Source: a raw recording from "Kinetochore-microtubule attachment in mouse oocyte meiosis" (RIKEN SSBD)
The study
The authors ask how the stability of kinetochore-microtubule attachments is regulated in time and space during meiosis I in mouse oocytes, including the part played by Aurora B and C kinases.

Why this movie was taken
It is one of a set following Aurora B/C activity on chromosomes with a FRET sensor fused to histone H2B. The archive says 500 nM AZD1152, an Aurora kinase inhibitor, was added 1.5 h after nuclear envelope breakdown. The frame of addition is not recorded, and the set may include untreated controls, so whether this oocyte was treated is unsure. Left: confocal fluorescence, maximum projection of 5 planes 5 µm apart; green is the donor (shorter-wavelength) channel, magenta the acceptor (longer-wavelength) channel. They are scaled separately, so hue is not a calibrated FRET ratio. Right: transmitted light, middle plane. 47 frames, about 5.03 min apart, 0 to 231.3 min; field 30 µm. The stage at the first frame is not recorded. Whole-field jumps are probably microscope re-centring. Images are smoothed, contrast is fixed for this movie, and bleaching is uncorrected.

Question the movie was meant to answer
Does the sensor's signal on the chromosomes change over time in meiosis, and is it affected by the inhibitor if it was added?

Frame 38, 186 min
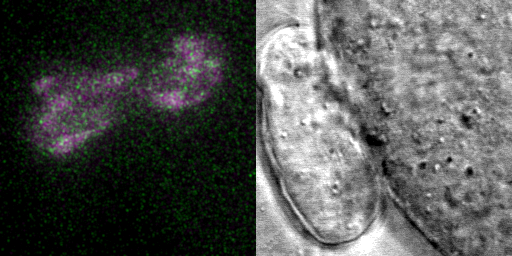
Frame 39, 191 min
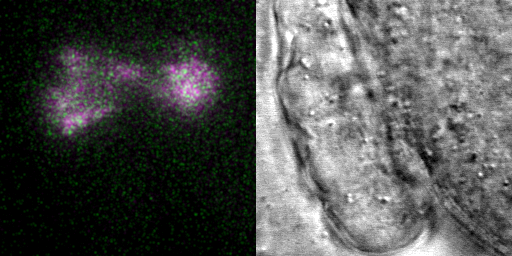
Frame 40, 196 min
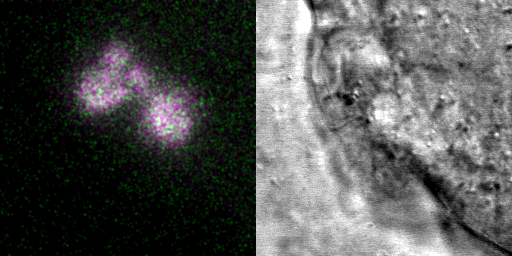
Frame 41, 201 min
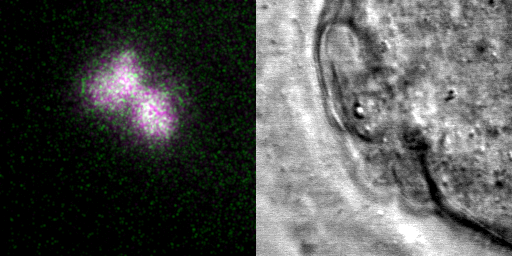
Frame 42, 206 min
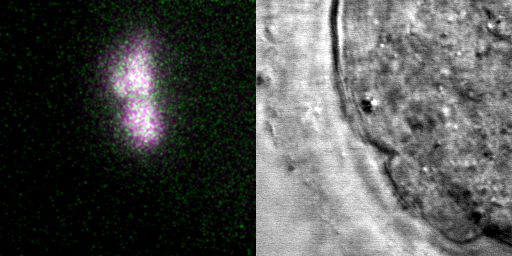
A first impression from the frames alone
A well-formed polar body seems to be lost: the lobe wrinkles, shrinks to a notch and leaves a smooth margin while the chromosome sets close to about 5 µm and stay separate. In the frames, a lobe of about 14 by 25 µm (186 min) wrinkles (191 to 196 min), shrinks to about 8 by 14 µm (201 min), becomes a notch with a small lobe (206 to 211 min) and is gone by 216 min. The set centres go from roughly 13 to 5 µm apart, then stop converging. From other work, oocytes with blocked Aurora B/C can extrude and then retract polar bodies (PMC3937256). Inference: failed cytokinesis would leave two sets in one cytoplasm. The competing reading is that the polar body rotated above or below the single transmitted-light plane. Retraction would not by itself prove drug treatment.

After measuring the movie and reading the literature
Polar body forms, then probably sinks back
In one mouse egg, the bulge that should become a small discarded cell with half of the chromosomes collapses within about 30 minutes in the plane imaged, and both chromosome groups probably end up back inside the egg.

The tests that would settle this, a z-stack, a membrane label, a 3D distance and untreated controls, cannot be run on these files. The claim concerns one oocyte.

In a normal first meiotic division the oocyte pinches off a small polar body with half of the chromosomes (established knowledge). This oocyte begins to do so. At 186 min a pale lobe of about 232 µm² holds one chromosome set while the other is in the oocyte. The lobe wrinkles, is reduced by 201 min to remnants of roughly 67 and 18 µm², leaves a notch at 206-211 min, and is absent from the plane in all four frames from 216 min. Over the same frames the sets approach from 13-15 to about 5 µm in projection and hold at 4-6 µm. The distance measure recovered synthetic pairs within about 0.5 µm. The observation is confirmed, though the dip between the sets is shallow.

Could the projection have produced it? In part. If the polar body rolled above or below the plane, the projected distance would fall and the lobe would leave the transmitted plane. Sets still 13 µm apart would then differ by about 12 µm in depth, which the 20 µm stack holds, so retained signal does not exclude this; one set in fact loses 12%. The geometry excludes rotation only for a near-equatorial plane; 5-10 µm off the equator it fails, and a dim band outside the margin may mean just that. What still favours retraction is the folding, the shrinking remnants and the notch in the plane, and the equal depth of both sets, 2.5-3.6 µm inside the cortex, for four frames. I put regression with both sets in one cytoplasm at about 80% and rotation at 16%.

The cause is untested. Aurora B/C inhibition is plausible from the record, but treatment of this oocyte is not stated. Complete retraction was seen in 0 of 3 other movies: two never reach anaphase, and L10 ends before the outcome is clear.

The nearest paper opened, PMC3937256, reports that mouse oocytes lacking Aurora B and C activity extrude and then retract polar bodies, and likens them to AZD1152-treated oocytes. Two reviews repeat the retraction or the cytokinesis failure. The source paper could not be opened. Only the 5 min timing and a projected plateau in one cell are left as new, and contact of two compact masses could explain the plateau. Interest is low.

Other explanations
1. Polar body rotated above or below the plane (about 16%). For: one transmitted plane, focus changes at frames 37-41, rotation shortens a projected distance, one set loses 12% of its signal, and an off-equator plane would let a polar body set overlie the oocyte inside the stack. Against: wrinkling, shrinking remnants and a notch in the plane; equal depth of both sets in 4 of 4 frames would be a coincidence.
2. Oocyte death or lysis (about 3%). Against: margin and texture intact and chromosomes compact to 231 min.
3. Cause other than the drug, such as light damage, sensor expression or spontaneous failure (about 30% if retraction is real). No control to test it.
4. Clipping or splicing (<1%). Chromosome signal is continuous, and from 216 min the cortex runs through the field beside the chromosomes.

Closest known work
PMC3937256 (opened): mouse oocytes expressing dominant-negative AURKC, which blocks both Aurora B and C, 'began to extrude PBs, but failed to complete cytokinesis and subsequently retracted the PBs' (Fig. 8A, Movie S4; H2B-mCherry and bright field, 20 min intervals), called reminiscent of oocytes in ZM447439 and AZD1152. Same: species, division, sequence of events and inhibitor named. Differs: genetic block, coarser interval, no set-separation measurement in the passages read. Left as new: 5 min timing and a projected distance plateau in one oocyte.
PMC4542505 (opened): review; AURKC-DN oocytes retract polar bodies.
PMC4534787 (opened): review; kinase-dead Aurora-C gives MI cytokinesis failure, partly recapitulated with ZM447439 and AZD1152.
PMC2903667 (attempted, not in the open collection): cited as the original report.

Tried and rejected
Tests that cannot be run: 3D separation, other transmitted planes, membrane or microtubule label, labelled controls. Geometry test: with 2 px jitter of the hand-read points no trial gave an exit below 10 µm if equatorial, but the fitted radius ranges 29-53 µm and modest off-equator planes break the argument, so it was withdrawn as evidence that excludes rotation. Signal retention was also withdrawn as exclusion: it shows only that neither set left the stack. The separation measure passed its positive control for equal pairs; with one set dimmed to half it can read up to about 2 µm low at 4-5 µm, but the real sets are not that unequal (2702 and 2186). L10 was rejected as a second case. No FRET ratio was attempted because channel scaling is arbitrary.

